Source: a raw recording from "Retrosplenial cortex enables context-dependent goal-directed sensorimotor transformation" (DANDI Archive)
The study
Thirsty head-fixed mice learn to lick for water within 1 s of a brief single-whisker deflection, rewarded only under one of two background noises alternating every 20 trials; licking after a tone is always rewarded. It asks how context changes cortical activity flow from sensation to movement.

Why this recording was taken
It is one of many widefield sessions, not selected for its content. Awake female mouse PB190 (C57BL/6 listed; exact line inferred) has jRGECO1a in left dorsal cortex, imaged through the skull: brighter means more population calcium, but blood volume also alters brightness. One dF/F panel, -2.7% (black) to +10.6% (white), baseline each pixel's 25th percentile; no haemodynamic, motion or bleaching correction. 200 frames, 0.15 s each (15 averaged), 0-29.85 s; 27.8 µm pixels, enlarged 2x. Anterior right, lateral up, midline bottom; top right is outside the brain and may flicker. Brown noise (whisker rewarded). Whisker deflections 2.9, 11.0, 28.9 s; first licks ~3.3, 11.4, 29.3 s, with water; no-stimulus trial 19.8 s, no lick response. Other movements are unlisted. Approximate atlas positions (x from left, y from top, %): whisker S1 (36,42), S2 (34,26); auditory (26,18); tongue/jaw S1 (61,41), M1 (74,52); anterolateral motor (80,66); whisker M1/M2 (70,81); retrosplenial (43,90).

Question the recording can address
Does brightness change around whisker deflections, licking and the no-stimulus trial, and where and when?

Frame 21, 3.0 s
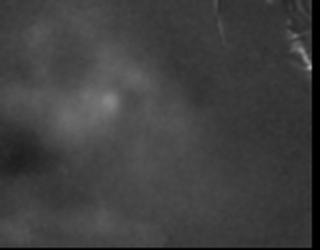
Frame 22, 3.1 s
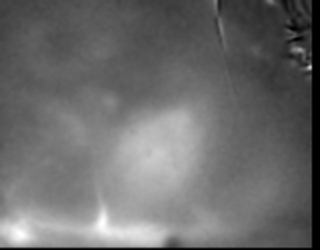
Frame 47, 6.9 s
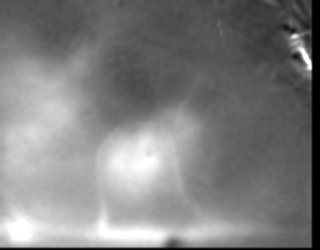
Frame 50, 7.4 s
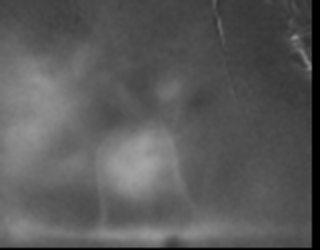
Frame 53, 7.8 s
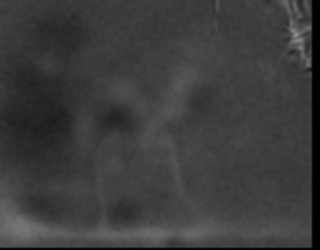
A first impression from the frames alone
All four limb surges that start from quiet begin while part of visual cortex is dim. Frames: a dark posterior patch is present at 3.0, 11.1, 21.5 and 28.9 s, one frame before the limb surges at 3.1, 11.3, 21.6 and 29.1 s. The patch lifts as each surge starts, although at 29.1 s it stays darker than its neighbours. The third surge has no listed deflection, so touch is not required. Inference: movement or arousal onset may terminate a low-arousal pause. Alternatively, the mouse may move mostly out of such states. Pauses are common here, so chance remains possible with four cases.

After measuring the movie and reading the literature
Dim visual patch before movement: probably coincidence
A part of the back of this mouse's cortex is dim just before all four surges of limb-area activity, but such patches are present in 62% of its quiet frames and before only 0 or 1 of 10 surges in four other recordings, so chance is the best explanation.

The tests that matter came out against the claim. In this clip a dim posterior patch precedes four of four limb surges, but such patches occupy 62% of quiet frames, and sliding the onsets through quiet time gives four of four 11-12% of the time. With the same criterion in four other calcium movies, a patch precedes 0 of 10 surges at the last frame, or 1 of 10 just before the limb rise, where about 3 are expected.

What is seen is described fairly. Limb sensorimotor cortex lights up abruptly from quiet just after three rewarded whisker deflections and once, near 21.6 s, with no listed event; an onset rule finds the same four. A patch darker than its surround precedes each. But the cases are unlike. Before the last two it is large and deep, one at the display floor. Before the first two it is 17 and 73 pixels below -1%, while posterior cortex overall is brighter than its quiet median, and the limb signal is already rising. By a stricter criterion only two of four count.

Nor does a surge clear a patch unusually well. Of 18 dim runs, 13 simply end in quiet. Equally dim patches without a surge recover about as much relative to posterior cortex, and at 29.1 s the patch stays over 2% below its ring. The lift is largely whole-field brightening. Three of four surges were triggered by experimenter-timed touches, so the animal did not choose those moments.

Some evidence leans the other way. Mean darkness percentile in this clip is 0.32 (p=0.095), and the same mouse's other session leans dark too. Fourteen onsets would reveal a strong rule but have only even odds of catching a moderate bias.

The cause of the patches is untested. They are probably local falls in population calcium in quiet wakefulness, since the single tdTomato control shows vessels and drift instead, without haemodynamic correction. Processing contributes: the 25th-percentile baseline makes each pixel negative about a quarter of the time, the floor clips depth, averaging 15 raw frames mixes pre- and post-onset activity, and a 30-s excerpt supplies only four onsets. None creates the patches, but together they help make a chance match look like a rule.

The passages read in the source paper do not treat this, and its trial averages subtract the pre-stimulus baseline. The nearest paper opened, PMC7758730, reports global desynchronisation and slightly lower mean fluorescence before choices. Nothing established here is new. I file it as an artefact of selection, not of the camera.

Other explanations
1. Surge/arousal onset ends a local pause. For: patches mostly gone within 2-3 frames. Against: 13 of 18 dim runs end without a surge; matched dips recover as well (each comparison 14-22 dips, which overlap in time); at frame 195 the patch is still 2.1% below its ring. Cause cannot be tested here. About 7%.
2. Mouse prefers to move out of posterior-dim states. For: main-movie mean percentile 0.32, p about 0.1; same mouse's other session also leans dark. Against: three of four onsets are stimulus-timed; 14-onset totals do not exceed chance. About 5%.
3. Haemodynamic or motion origin of the patches. Against: tdTomato local residual SD 0.26% vs 0.82%, no blobs in 16 frames, patches change within 0.15 s without following vessels. For: one control mouse, no haemodynamic correction. About 10% for a substantial part (a separate question from 1-2).
4. Display/baseline: each pixel is below zero in about a quarter of frames by construction, and -2.7% clips the floor. This adds to the base rate of dim quiet frames.

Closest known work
Nearest: PMC7758730 (opened by passages), widefield GCaMP in task mice: pre-stimulus 3-6 Hz power falls globally before choice trials and mean baseline fluorescence shows a small significant decrease before choices. Same: widefield state before a response. Differs: global and averaged, not a local posterior patch tied to surges; 0.15 s frames cannot resolve most of 3-6 Hz. Nothing established here is left as new.
PMC5883328 (opened by passages): widefield voltage imaging; V1 and limb cortex depolarise at running onset. Same: V1 and limb rise together. Differs: voltage, running; no test of a preceding dim state in the passages read.
PMC10238096 (opened by passages): requiring stillness before movement itself produced a fall in axonal fluorescence before onset, a warning about selected quiet windows. Differs: cholinergic/noradrenergic axons.
PMC10089924 (opened by passages): arousal reduces synchrony in mouse visual cortex. Differs: astrocyte focus.
PMC12632314 (abstract only): induced local ON/OFF periods in awake mice. Differs: optogenetic.

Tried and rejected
Tests that came out against the claim: base rate/circular shift in the main movie (p about 0.11); same criterion in four other calcium movies (0 or 1 of 10, 2.9 expected); matched recovery of dips with and without surge.
Posterior mean, minimum, 5th percentile, dark area and contrast at 0, 1 and 3 frames before onset: no significant darkening; random-draw p in the main movie 0.23 (mean), 0.15 (minimum), about 0.1 one frame earlier. Re-timed before the limb rise: pooled percentile 0.48, p=0.39. Dim patch anywhere in cortex: pooled percentile 0.42, p=0.16.
Results against my reading: main mean percentile 0.32, p=0.095; frame 144 has unusually strong local contrast (percentile 0.09-0.10), as does the PB185 onset at 15.3 s (0.01-0.06), although posterior cortex overall is bright there; one PB187 onset is darkish three frames earlier (0.12).
PB187's raw posterior minimum in a check is contaminated by a static dark edge (-1.7), so the box was moved inward in checks. Positive check: the measures do register visible dark patches (frames 54-63, 103-110, 132-144).

